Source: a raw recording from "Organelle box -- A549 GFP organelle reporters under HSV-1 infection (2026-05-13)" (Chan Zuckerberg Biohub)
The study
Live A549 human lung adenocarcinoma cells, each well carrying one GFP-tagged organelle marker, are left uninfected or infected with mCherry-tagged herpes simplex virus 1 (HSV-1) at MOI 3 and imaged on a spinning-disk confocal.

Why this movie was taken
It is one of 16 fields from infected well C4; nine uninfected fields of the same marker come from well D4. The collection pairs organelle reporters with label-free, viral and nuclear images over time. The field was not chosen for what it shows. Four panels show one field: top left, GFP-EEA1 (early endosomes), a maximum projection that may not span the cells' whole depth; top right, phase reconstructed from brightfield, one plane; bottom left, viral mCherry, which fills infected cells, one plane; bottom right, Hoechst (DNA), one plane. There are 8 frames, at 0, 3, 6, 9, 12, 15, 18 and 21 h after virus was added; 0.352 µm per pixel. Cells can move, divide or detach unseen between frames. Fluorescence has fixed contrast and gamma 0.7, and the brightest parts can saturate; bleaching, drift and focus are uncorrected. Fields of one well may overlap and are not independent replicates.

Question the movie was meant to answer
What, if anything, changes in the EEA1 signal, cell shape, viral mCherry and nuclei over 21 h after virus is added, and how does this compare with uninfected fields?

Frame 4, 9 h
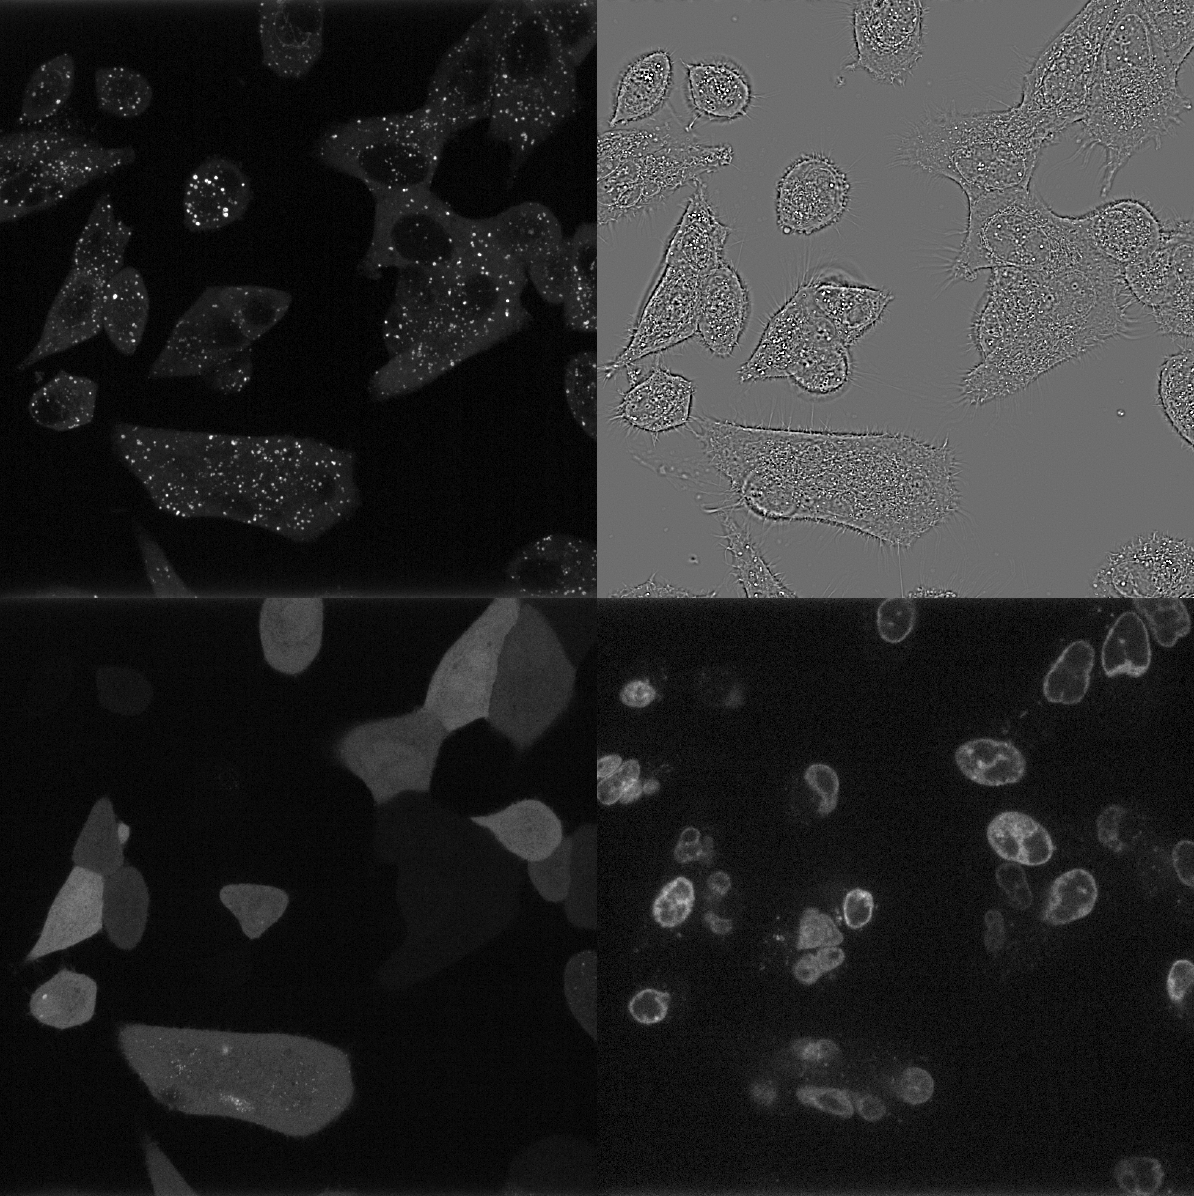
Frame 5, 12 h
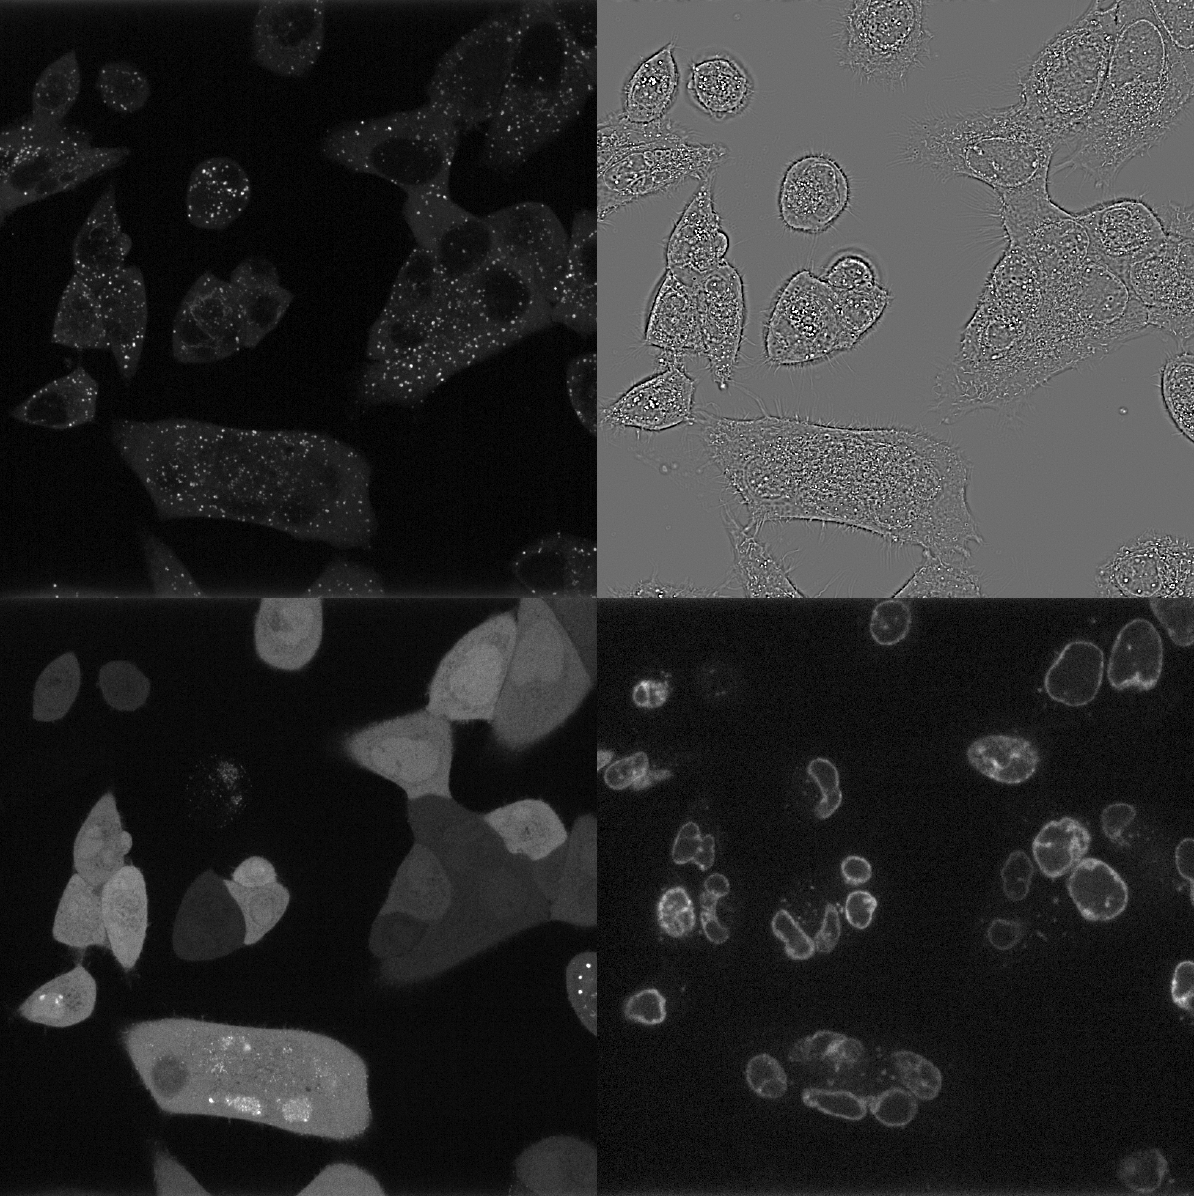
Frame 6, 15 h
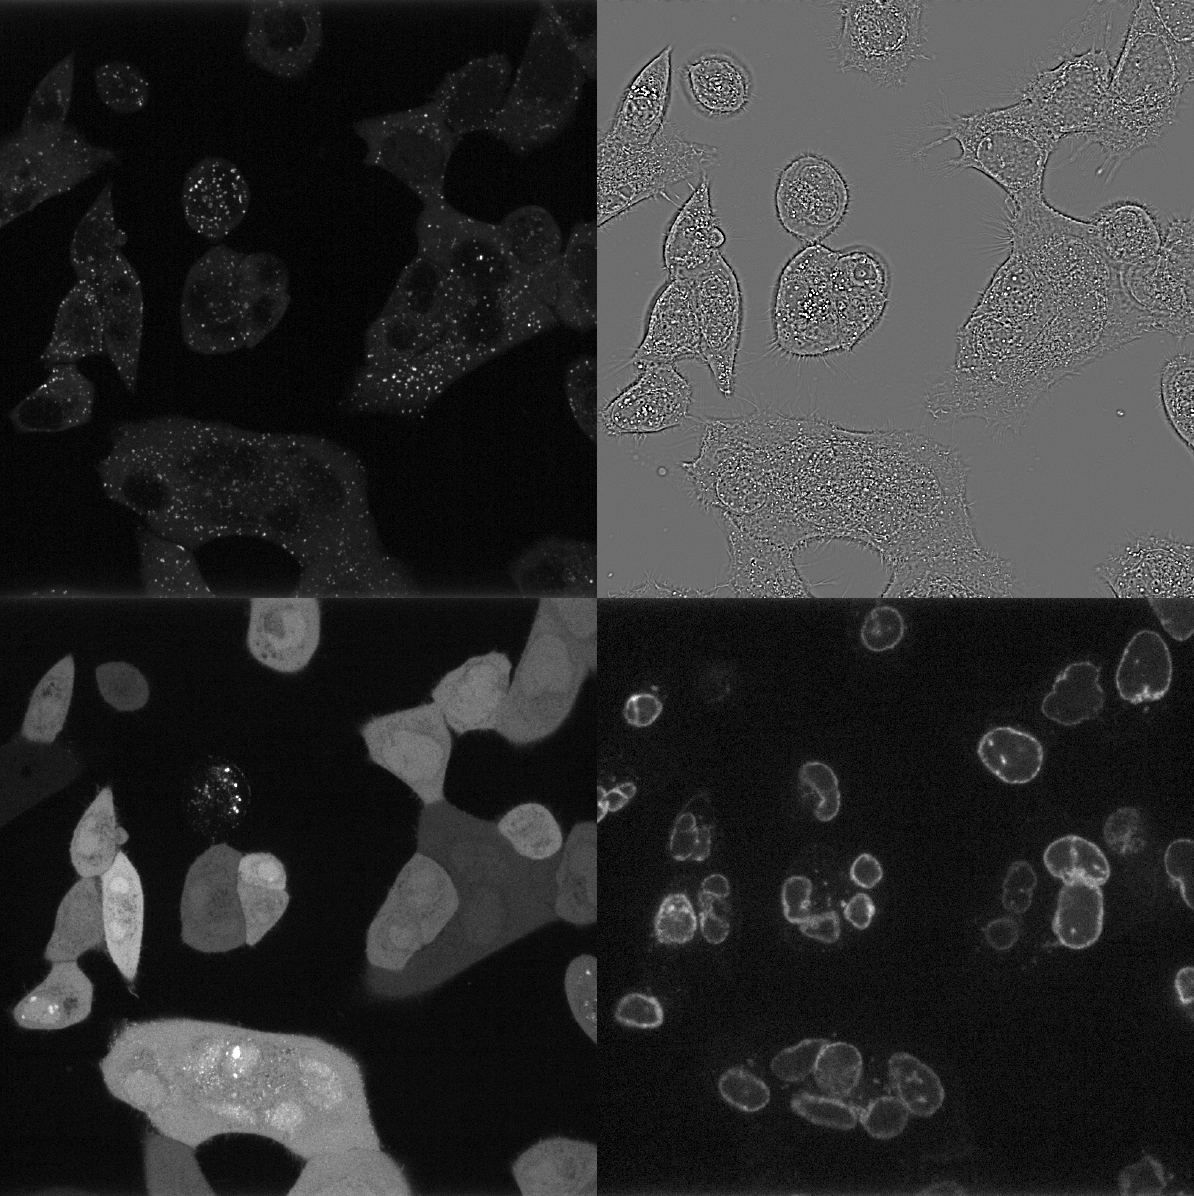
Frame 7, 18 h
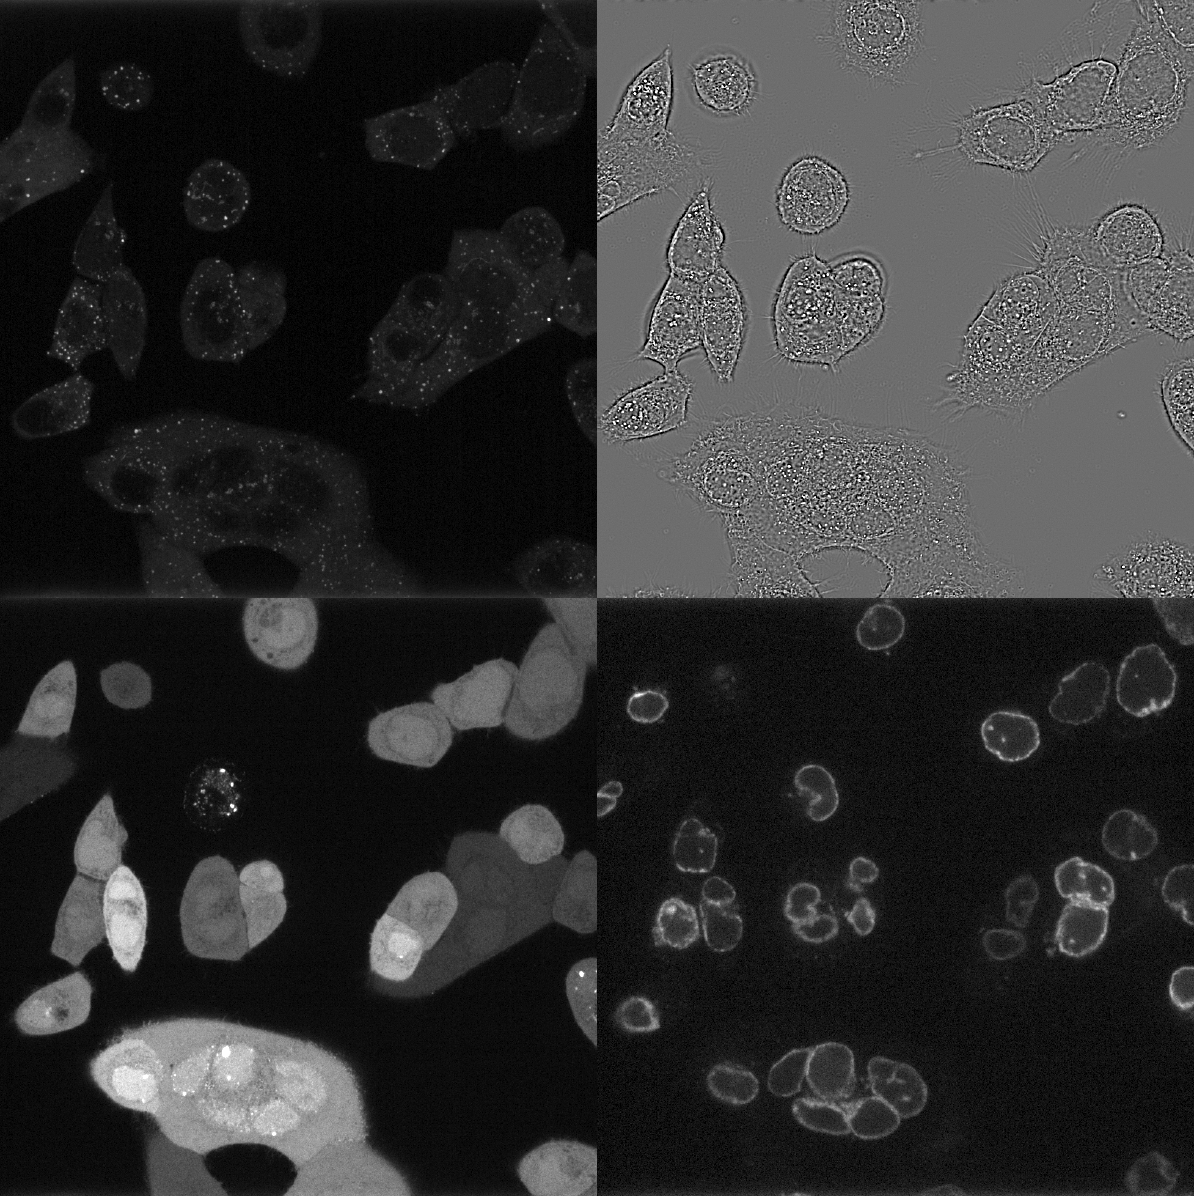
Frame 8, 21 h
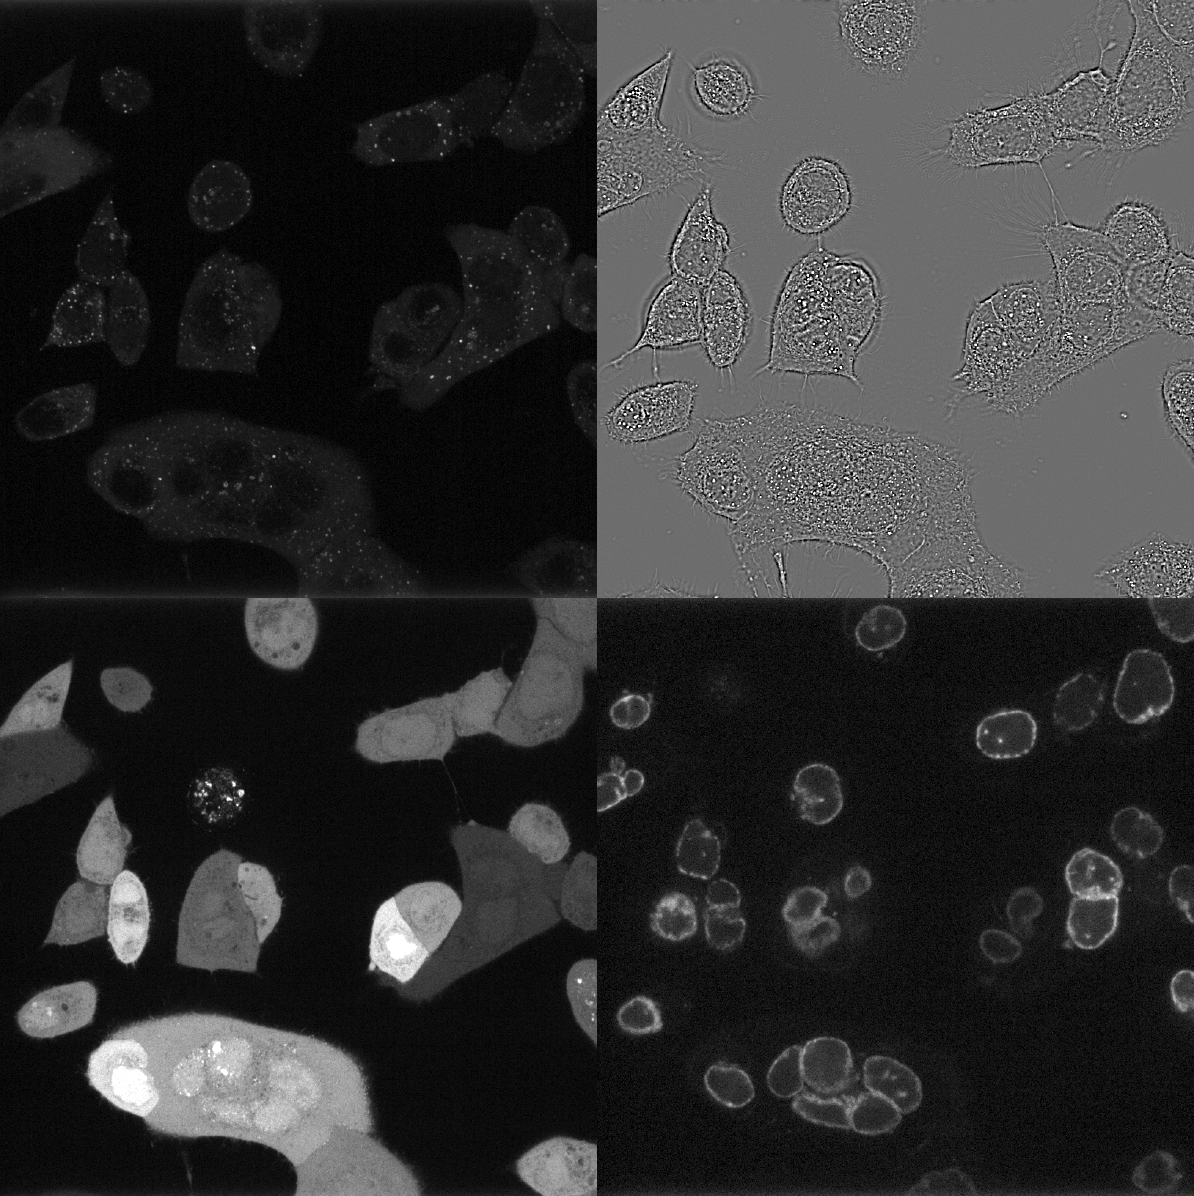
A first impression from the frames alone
Late starters repeatedly overtake earlier-expressing neighbours. Seen: three cells reverse rank. The right-hand spindle is dimmer than its tapered neighbour at 9 h and brightest of its group by 15 h. The lower cell of the right pair and the left-end cell of the lower body are dark relative to their surroundings at 12 h and among the brightest at 18–21 h, while the earliest expressers have levelled off. The large central cell also starts late but stays dim, so lateness alone does not cause a surge. Inference: a high dose from infected neighbours, release from restraint, or a different ceiling set by cell state. Rounding thickens cells and could raise one-plane signal, but nuclei saturate while outlines change little.

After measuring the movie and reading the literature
Some infected cells outshine earlier-glowing neighbours
In herpes-infected lung cells a few cells overtake neighbours whose viral glow began earlier, but in 72 tracked cells from one well a late start did not predict a surge (only 4 of 20 late starters beat the typical early cell), and overtaking was about as common as chance predicts.

Two of the three named crossings are sound and one is uncertain, but being late does not explain them.

The spindle B rises from 66 at 9 h to 610 at 21 h while tapered neighbour A stays near 240–266; the two have equal area. Cell G rises from 50 at 12 h to 787, past partner H (460) and patch I (102). Cell F ends above the body around it (824 against 487), but its dark state at 12 h is a disc inside its nucleus where cells overlap. Only G starts after 11 h; B and F cross the same threshold by 9 h.

I tracked 72 cells in four infected fields of one well. Of 20 starting after 11 h, 4 end above the median of the 28 that started by 9 h. Late cells are not faster over the first 3, 6 or 9 h after onset; fixed thresholds bias this test negative, and onset scaled to each cell's maximum shows no relation. Overtaking after 12 h occurs 58 times against 55 by chance, in both measures. That test finds a moderate planted rule every time and a weak one in 64% of runs, so a weak or rare effect could be missed.

Some measurements lean the other way. The earliest cells gain least after 12 h (median 86 against 149–190), half-maximum time correlates weakly with maximum, and the main field has more reversals than expected, without significance. Early plateau is therefore partly seen. Cell A, which keeps its EEA1 spots and textured DNA, may be a stalled infection: one case, cause untested.

Could the imaging make this? mCherry is one plane, so overlap can hide a cell (F, perhaps G early) and thickness or focus can change levels; brightness follows neither area nor diffuse GFP, but volume was not measured. The GFP maximum projection affects only the spot and diffuse-GFP measures. Clipping lowers F and G. Three-hour sampling blurs onset, and the three cells were picked by eye as striking. Camera drift is unlikely, since neighbours diverge within frames.

The best account is ordinary variation with crossings by chance, about 80%. Secondary high-dose infection and cell state are untested. Nearest known work, PMC5161387, already reports mostly stable brightness ranks with a minority switching; PMC5676043 reports wide variation in lag, slope and total. What remains is a description of the same kind of variation in A549 cells.

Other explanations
1. High-dose secondary infection. Untested: no spread block, no genome count. For: G crosses at 12.1 h beside larger expressing cells. Against: cells crossing after 11 h end at a median of 223 against 323–375 in earlier classes (they have also had less time), and age-matched gain is not higher; B starts too early to need a second round (inference). About 7% as a contributor to the named cells.
2. Early plateau or different ceiling. Partly seen: early cells gain least after 12 h. A stays near 250 from 9 h, keeps EEA1 spots (14% of area against 3% in B) and textured DNA by eye. Cause untested; across 72 cells spot area against mCherry is only rho -0.23, p = 0.055. This can coexist with the main account and explains A/B best.
3. Thickness, rounding, focus. Against: 21 h mCherry does not follow area (rho 0.04) or diffuse GFP (rho -0.09), both weak proxies; nuclear rims of G and F are in focus. Volume and integrated mCherry were not measured. About 8% as main cause.
4. Cell overlap in one plane. Likely for F before 18 h and possible for G/H/I before 12 h; it can falsify onset, less so late brightness.
5. Drift of camera, display or exposure. Against: A, L and J plateau in the same frames in which B and G rise; control percentiles constant.

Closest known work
Nearest: PMC5161387 (opened in part). mCherry HSV-1 in Vero cells: relative brightness mostly maintained from 4 to 16 h; at MOI 100 under 10% of the lowest group reach the highest group and vice versa, less distinct at MOI 10; focus shift is offered as one cause; fluorescence correlates with replicating genome number. Same: rank switching quantified as a minority. Differs: Vero, higher MOI, ranked by 4 h brightness rather than onset. Left as new: only that such crossings are seen in A549 at MOI 3 to 21 h, with numbers for one well.
PMC5676043 (opened in part): CFP HSV-1 in H1299; lag, slope and total each vary (CV 0.34, 0.74, 0.88); about 10% slow or stop, largely after division. I saw no lag-slope correlation in the passages read.
PMC5671993 (opened in part): onsets differ by more than 3 h at MOI 5, less at MOI 20; no plateau.
PMC10901367 (opened in part): single neurons, two reporters; early and late onset weakly correlated.
PMC8100109 (opened in part): poliovirus distributions of slope, maximum and midpoint.
PMC5094736 (abstract only): HIV spread between cells gives earlier onset by multiple infection.
PMC10374626, PMC6570482 (abstracts only): HSV-1 outcome varies with cell state or between single cells.

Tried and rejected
- Late means steeper: negative rho at thresholds 15, 30 and 60 (-0.38 to -0.48), about 0 at 10% of maximum, 0.16 and 0.14 (not significant) at half-maximum.
- Age-matched gain at 3, 6 and 9 h after onset: negative in all sets.
- Excess of reversals: none, pooled or by field, in either measure.
- Area, diffuse GFP and EEA1 spots as predictors of mCherry: none significant at 21 h.
- A per-field count of late winners at a threshold of 30 units left too few late cells to use (0, 1, 5, 0 after 11 h; 0 of 6 above their field's early median). At that threshold G crosses at 10.7 h, so 'late' depends on the cut.
- Cells that fused, left the field or could not be followed were left out (e.g. bright crescent of C_4_10, two-half cell of C_4_2); selection by one hand could bias counts. Some masks include neighbours.

